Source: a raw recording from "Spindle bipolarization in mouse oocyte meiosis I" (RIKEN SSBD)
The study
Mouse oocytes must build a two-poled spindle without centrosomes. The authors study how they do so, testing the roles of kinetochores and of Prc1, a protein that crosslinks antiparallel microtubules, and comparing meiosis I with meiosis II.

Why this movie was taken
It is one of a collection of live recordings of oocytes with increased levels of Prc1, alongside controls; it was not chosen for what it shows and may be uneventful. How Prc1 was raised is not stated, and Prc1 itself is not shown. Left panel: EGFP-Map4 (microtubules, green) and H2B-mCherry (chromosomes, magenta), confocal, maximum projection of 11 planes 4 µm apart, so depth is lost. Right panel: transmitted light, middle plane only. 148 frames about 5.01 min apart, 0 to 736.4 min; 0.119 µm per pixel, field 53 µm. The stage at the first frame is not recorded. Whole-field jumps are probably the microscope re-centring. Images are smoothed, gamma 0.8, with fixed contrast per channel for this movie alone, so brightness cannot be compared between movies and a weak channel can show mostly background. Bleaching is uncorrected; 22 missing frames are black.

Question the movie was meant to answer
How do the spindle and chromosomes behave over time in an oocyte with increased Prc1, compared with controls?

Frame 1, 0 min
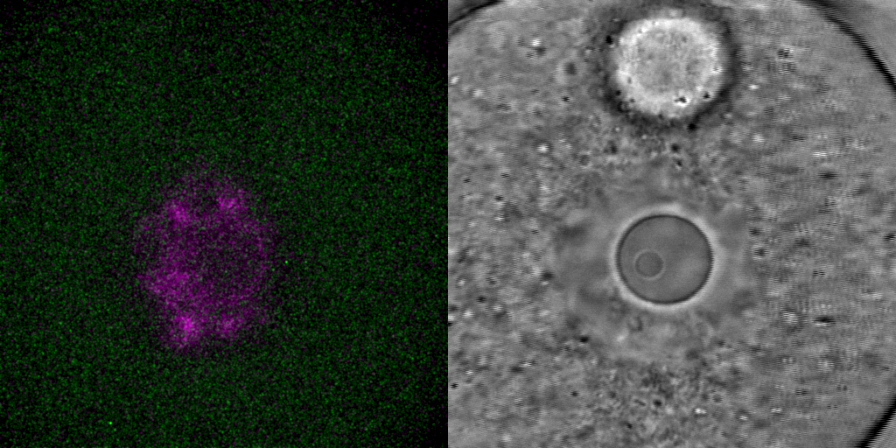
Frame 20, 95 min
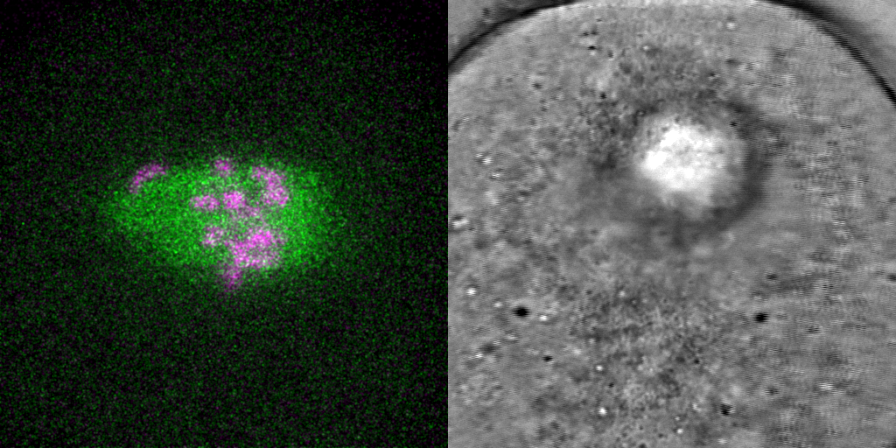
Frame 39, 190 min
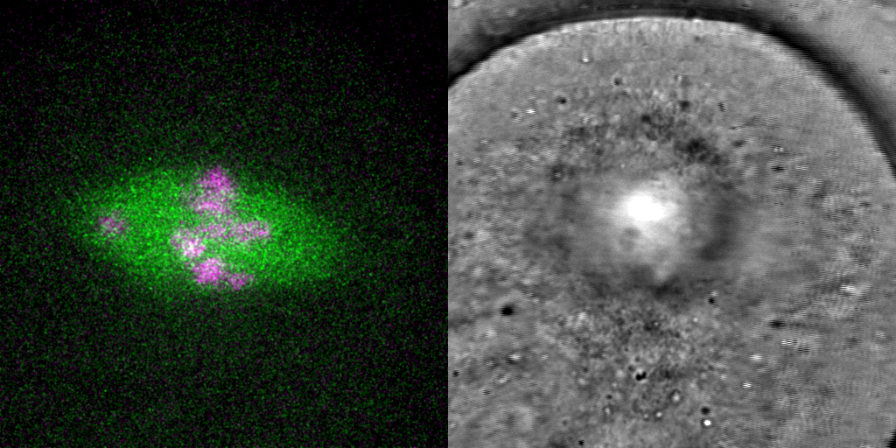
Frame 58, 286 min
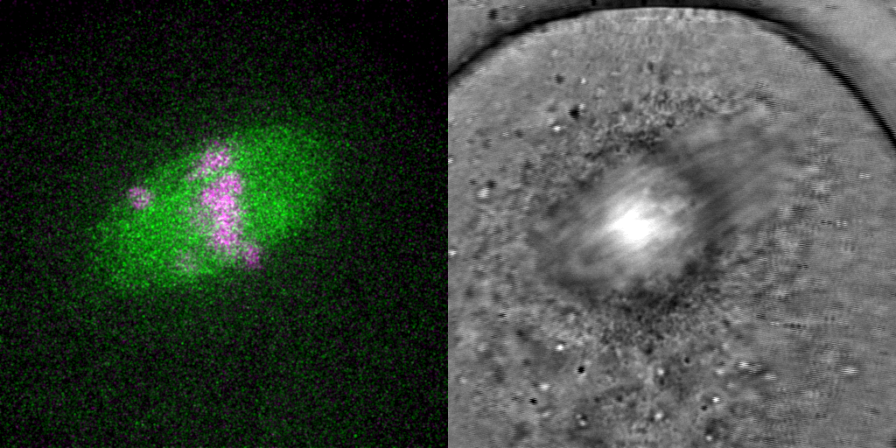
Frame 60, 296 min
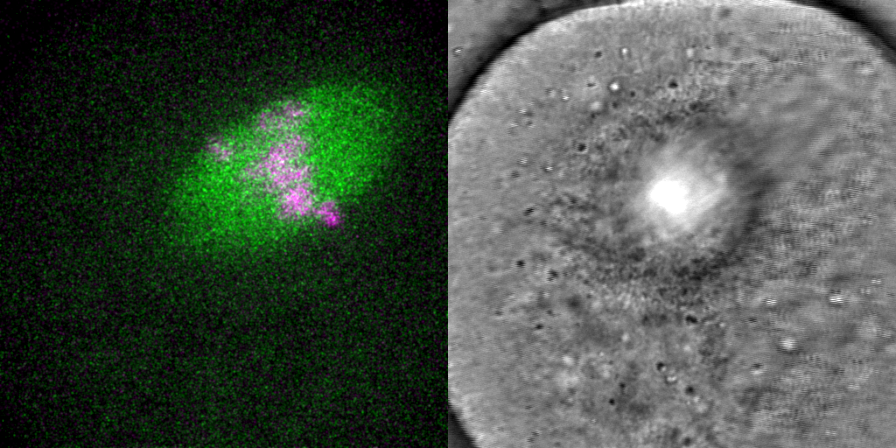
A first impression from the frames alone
Microtubule bands bridge the two foci before the array fills in, with chromosomes in rows between them. At 40 min Map4 marks two foci on opposite sides of the chromatin. At 60 min, before most of the microtubule increase, Map4 forms bands running from one focus to the other, and chromosome bodies lie in roughly three rows along these bands, some paired about 6-7 um apart along the axis. This suggests that the axis may be set by direct bridging between foci rather than by sorting a ball of chromatin-nucleated microtubules, and it would explain why no ball stage appeared. Antiparallel bundles are the expected substrate of Prc1, but Prc1 is not imaged and the foci were opposed before bundling, so chance placement of foci is an equal explanation.

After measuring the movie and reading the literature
Two early microtubule foci foreshadow the spindle axis
In the one mouse egg cell with extra Prc1 that could be examined, two clumps of microtubules lay on opposite sides of the nucleus before its envelope broke, and within about 15 minutes of breakdown a two-ended band of microtubules lay along the line between them with no round stage; what caused this was not tested.

First, what could not be tested. There is one high-Prc1 oocyte, one control, no label for Prc1 or organizing centres, and only projected images. Cause is therefore open, and everything below concerns 1 of 1 oocyte.

A mouse oocyte normally wraps its chromosomes in a round mass of microtubules after the nuclear envelope breaks and takes hours to make two poles. This one did not. Its envelope broke at 35-40 min. The array was elongated when first continuous at 50 min and kept a length/width of about 1.7 or more in the frames measured to 145 min, at any of three thresholds. The control was also uneven or elongated for the first minutes after breakdown, then rounded up (1.05-1.4 until about 255 min) before elongating.

The bands are real. At 50-60 min two Map4 bands 4-5 um apart run along the line between the foci, well above null lines; none is seen along the central line at 40-45 min. Chromosomes lie in three rows alternating with the bands, the middle one in the dark gap. By 60 min over half the final signal is present, so the telling frames are 50-55 min. Projection of planes 4 um apart could make a thin sheet or cage, holed by chromosomes, look like two bundles. The map of pixel overlap does not decide it, and weaker, wider streaks at other angles appear in the control.

Two foci, and no others, are detected from 10-15 min before breakdown, first about 22 um from the chromatin and then at its sides. Their line is within about 10 degrees of the later axis, but oocyte rotation of that size is not excluded, and any two foci define some line. The line precedes the bridge, which counts against bridging as the event that sets the axis. The brighter band is centred on the chromosomes and weakens towards the foci, so a pure focus-to-focus mechanism is not shown either.

The control had four or five maxima, mostly on one side, so it differs in geometry as well as Prc1. The source paper already reports that raised Prc1 skips the apolar phase and reaches spindle microtubules. HSET excess also skips the ball. Unfragmented centres nucleate locally without faster bipolarity, which weakens geometry as sole cause. Prc1 alone and Prc1 acting on a favourable layout are equally likely, 0.35 each. What is left as new is the pre-breakdown two-focus layout and the band and row arrangement in one cell, not found in print in ten searches and partial reading. The deciding test is focus number and angle before breakdown, with an MTOC marker, in many control and high-Prc1 oocytes.

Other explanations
1. Prc1 alone, focus geometry incidental (0.35). For: published population effect, 9 v 9 oocytes. Against: the axis follows the pre-NEBD line here, but a subtended angle above 110 deg has about 0.4 probability for two random directions in a plane (my arithmetic), so this is weak.
2. Focus geometry alone, Prc1 irrelevant (0.2). For: the single control had 4-5 maxima, mostly one-sided, and rounded up, so geometry and Prc1 are confounded. Against: BicD2-CT oocytes with unfragmented MTOCs had control-like bipolar timing, and the paper's acceleration across its set.
3. No discrete bundles: a thin array, sheet or cage whose gap is chromosomes displacing microtubules (0.1 as the whole story, likely a contributor to the two-band look). For: middle chromosome row in the valley; correlation -0.17 at frame 11; 11 planes 4 um apart, projected, cannot separate the two. Against: correlation turns positive at frames 12-17 and the lower row overlaps the lower band.
Noise, drift or bleed-through as origin of the bands: excluded.

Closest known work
Nearest: PMC7253481 (opened, passages), same experiment; skipping the apolar phase is its result. Left as new: only the focus geometry and band/row layout, in one oocyte.
PMC5797964 (opened, passages): slight HSET excess gives bipolarity at 1 h 19 min against 4 h 3 min in mouse MI, 'skipping the microtubule ball stage', chromosomes scattered pole to pole, described as a shift to outside-in assembly. Same kind of outcome; different protein, with aMTOC sorting rather than two pre-placed foci.
PMC4501430 (opened, passages): MTOCs normally stretch and fragment on the nuclear envelope; unfragmented ones nucleate locally after NEBD yet timing stays normal. No Prc1.
PMC12457643 (opened, passages): normal route, apolar sphere then KIF11 sliding.
PMC12214816 (opened, passages): MPS1 controls Prc1-driven bipolarization.
Abstract only: PMC5051731 (asters converge on chromosomes in mouse oocytes, fitting the inward move), PMC6168266 (Plk4 excess accelerates spindle assembly), PMC4728446 (PRC1 bridging fibres in HeLa and PtK1 mitosis).

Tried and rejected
Noise or a lucky line: rejected with displaced null arcs. H2B bleed-through: rejected at frames 9-10.
Tests that went against or were inconclusive: rotation-corrected axis match, inconclusive; bands unique to high Prc1, not supported, since the same search finds valleys in the control; control never elongated early, false, it is 1.4-2.0 at frame 5; band gap clearly fading, not clean (best valley ratio 0.69, 0.81 at an unrelated angle, 0.73 at frames 16, 18, 20); both foci at 20 min, only one passes z 4; chromosome exclusion, mixed sign. Row partners as two halves of one bivalent: not supportable, bodies are unresolved and spacings run 4.3-10.1 um.
Could not be run: single-plane test of continuous bundles, MTOC or Prc1 label, more high-Prc1 or two-focus control oocytes, focus ablation.

